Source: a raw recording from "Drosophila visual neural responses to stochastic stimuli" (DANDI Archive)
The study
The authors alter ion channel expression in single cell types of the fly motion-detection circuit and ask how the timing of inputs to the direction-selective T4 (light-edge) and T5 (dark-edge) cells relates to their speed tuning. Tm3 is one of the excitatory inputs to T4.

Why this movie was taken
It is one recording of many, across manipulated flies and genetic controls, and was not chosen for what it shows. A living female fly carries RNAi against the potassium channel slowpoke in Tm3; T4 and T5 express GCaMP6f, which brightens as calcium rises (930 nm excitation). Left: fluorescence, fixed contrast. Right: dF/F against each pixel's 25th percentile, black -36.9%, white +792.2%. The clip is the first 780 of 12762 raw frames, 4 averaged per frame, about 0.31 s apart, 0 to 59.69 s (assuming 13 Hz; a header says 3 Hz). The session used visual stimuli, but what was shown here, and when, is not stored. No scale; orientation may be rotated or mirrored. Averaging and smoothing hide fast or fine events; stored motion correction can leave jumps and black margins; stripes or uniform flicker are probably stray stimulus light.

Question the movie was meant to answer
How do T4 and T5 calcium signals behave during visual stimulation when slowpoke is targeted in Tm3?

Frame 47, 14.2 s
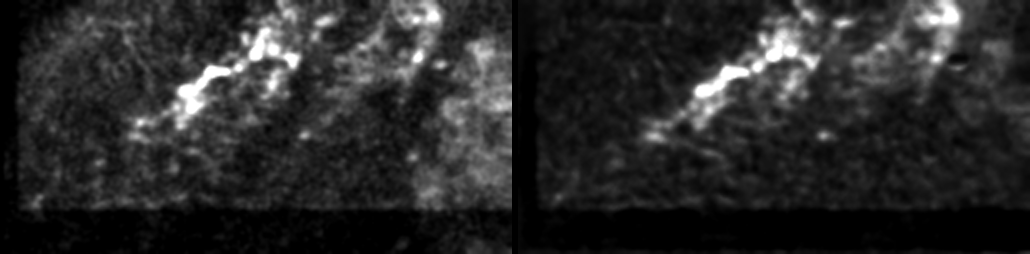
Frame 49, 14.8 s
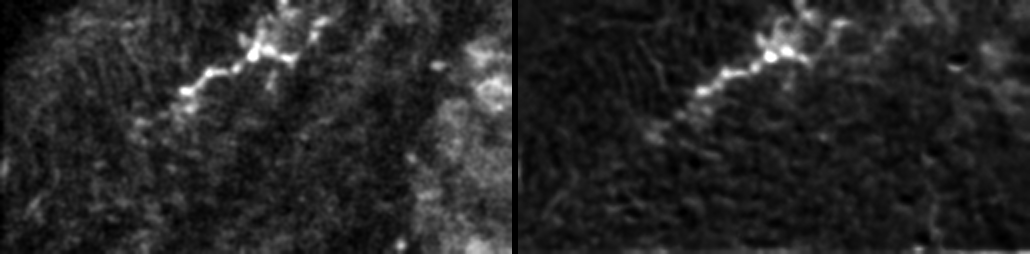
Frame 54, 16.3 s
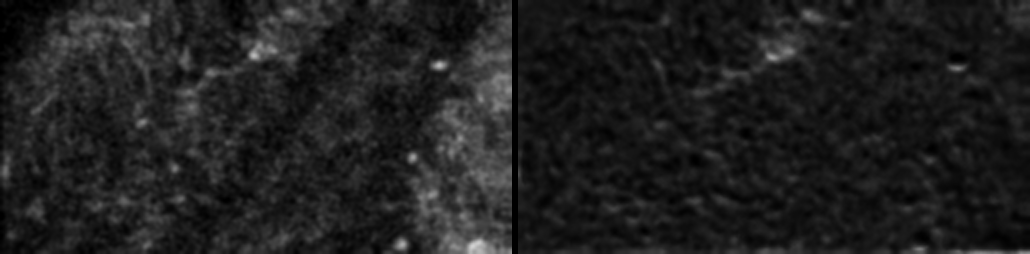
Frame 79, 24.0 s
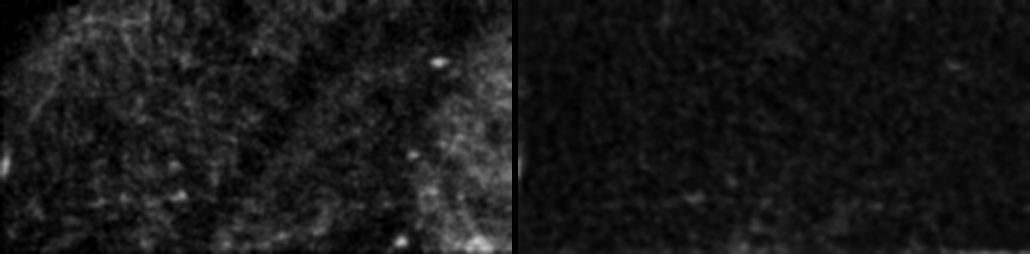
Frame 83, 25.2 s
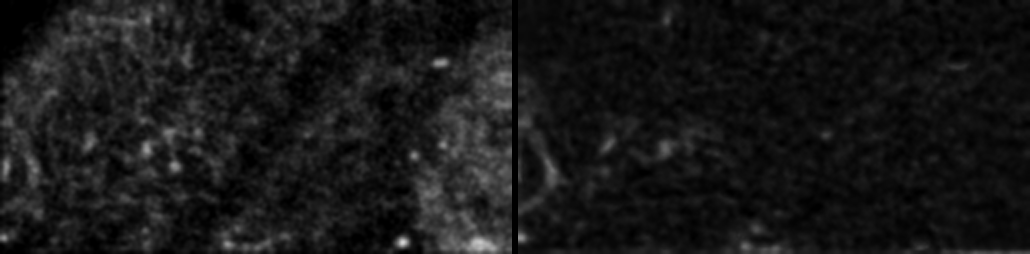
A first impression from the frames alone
One bouton-sized swelling appears active in both light and dark phases and in both sweep directions. The frames show an isolated punctum at 14.2-14.8 s. A punctum at the same place recurs weakly at 25.2-25.5 s, becomes the brightest swelling of its chain at 45.8 s, and is weakly active at 49.2 s. The bright second band also covers this place at about 33.2 s. The notes mention only the 14.2 s event, as a possible depth artefact, and recurrence at one spot argues against that. T4 and T5 are expected to be polarity-selective and direction-selective. Inference: T4 and T5 terminals overlap here, or a terminal is unusually broadly tuned, or it is spontaneously active.

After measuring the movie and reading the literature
One spot seen at light and dark edges
One tiny spot in a fly's motion-vision layer brightens at both light and dark edges, as do a minority of spots in four of six flies, two of them controls; whether it also answers opposite directions, and whether it is one nerve ending or several too close to tell apart, was not settled.

What is not shown comes first. No test here can separate one terminal from two: that needs T4-only and T5-only indicator and repeated trials. Response in both sweep directions is not established. At a strict cut the spot responds in 2 of 4 sweeps, one light (z 8.2) and one dark (18.6); the other dark sweep gives 5.6 and the other light sweep 3.3, and the direction of the stronger dark sweep is unresolved.

What is seen is recurrence. In 7 of 7 frames tested around 14, 25.5, 45.6 and 49 s, a spot lies within 3.2 displayed pixels of (306,131), which chance seldom gives (0-0.05 each), and fitted centres agree to 1-3 pixels. Landmarks keep their brightness, so a pure focus change is unlikely, although the fly moves near 14 s. At 33.2 s the band as a whole is bright and no separate spot is found.

Light and dark events can be told apart from background light and from two tissue regions that answer only one kind. I infer that these are the lobula, with T5 dendrites, and tissue belonging to T4.

Is the spot unusual? Seven of 145 response peaks in this movie are mixed, and 44 of 582 over six movies: 15/137 in another slo RNAi fly, 19/147 and 3/78 in two controls, none in two movies, one of poor quality. Two further places in this movie, (314,34) and (320,15), rise in all four events. So mixed spots are a minority, not unique and not confined to slo RNAi; six flies cannot compare rates.

The likeliest cause, untested, is overlap: one T4 and one T5 subtype share each stratum, and both are labelled. A late peak at 14.2 s, after one shared with neighbours, fits several sources. Against it, mixed peaks are fewer than independent responses would give in all six movies (7 against 28.8 here), partly a selection effect, and centroids never separate. I therefore put overlap at about 65% and a truly mixed terminal at about 15%; a novel terminal type in a publishable sense is about 6%.

Averaging four frames, smoothing, a single plane and one trial per sweep could all make one mixed spot from separate terminals. The nearest paper I opened excludes pixels of low contrast selectivity without, in what I read, counting them; only the counts here are new. The source paper could not be opened.

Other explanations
1. One terminal responding to both polarities, about 15%. For: coinciding centroids; mixed peaks are a minority, not general blur. Against: spot size and registration error cannot isolate one terminal; light and dark amplitudes differ. 
2. Motion, depth or processing artefact, about 10%, mainly for the 14.2 s event. Shifts reach ~4 px at 13-16 s, with cut margins, and light evidence at the strict cut rests on this event alone. Against: landmark brightness is steady and the spot lasts three frames. The control with the most mixed spots (19/147) also has the heaviest motion. 
3. Spontaneous activity, about 6%. Against: peaks fall in visual events, and this place leads (314,34) at 14 and 25.5 s but lags at 33 and 45 s. Weakened because the 33 s peak is not clearly this spot. 
4. Stray light, under 2%: slow, broad background versus a brief local spot. 
5. slo RNAi in Tm3, about 2%: two controls also have mixed spots; six flies are too few to compare rates.

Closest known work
Nearest: PMC13211874 (opened: passages and Methods). T4/T5 terminals imaged with ON and OFF edges in four directions; pixels below contrast selectivity 0.5 are excluded 'to obtain clean T4 or T5 responses' for receptive-field mapping. Same: implies that low-selectivity pixels occur. Differs: trial-averaged and identified stimuli; in what I read, no count or cause of such pixels. Left as new here: only the counts in this dataset (44 of 582), from single sweeps. 
PMC4496578 (opened: passages): T4 and T5 subtypes end in shared lobula plate strata; no imaging. 
PMC7069908 (opened: passages): review; T4 respond little or not at all to OFF edges, T5 mostly fail to respond to ON edges. 
PMC5047565 (opened: passages): terminals imaged with gratings, including diagonal motion; no polarity test in the passages read. 
PMC8371135 (opened: passages): T5 inputs carry ON and OFF information in a contrast-opponent way. 
PMC5737883 (opened: passages): reverse-phi in T4/T5 dendrites; not about terminals. 
PMC5582866, PMC6338461: search openings only.

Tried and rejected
Cannot be run: T4-only or T5-only indicator, raw rate, repeated trials, known stimulus order. 
Came out against the finding: all-four-event response at z>6 (0 of 582); separate spot at 33.2 s; sweep sense of the second dark event. 
Came out against simple overlap: mixed peaks below independence in 6 of 6 movies; no separation of centroids. 
Came out in favour of recurrence: landmark registration, position against chance, landmark brightness, no repeated frames. 
Positive control: the same search returns many light-only and dark-only peaks (109 and 29 in the main movie). 
Processing: 4-frame averaging (0.31 s) and 1 px smoothing merge neighbours and fast successive events, a single plane projects depth, and a 60 s excerpt gives one trial per sweep; these could produce the mixed spot from separate terminals. The fixed display contrast saturates bright frames (109), so amplitudes there are lower bounds. dF/F was not used for any measurement.

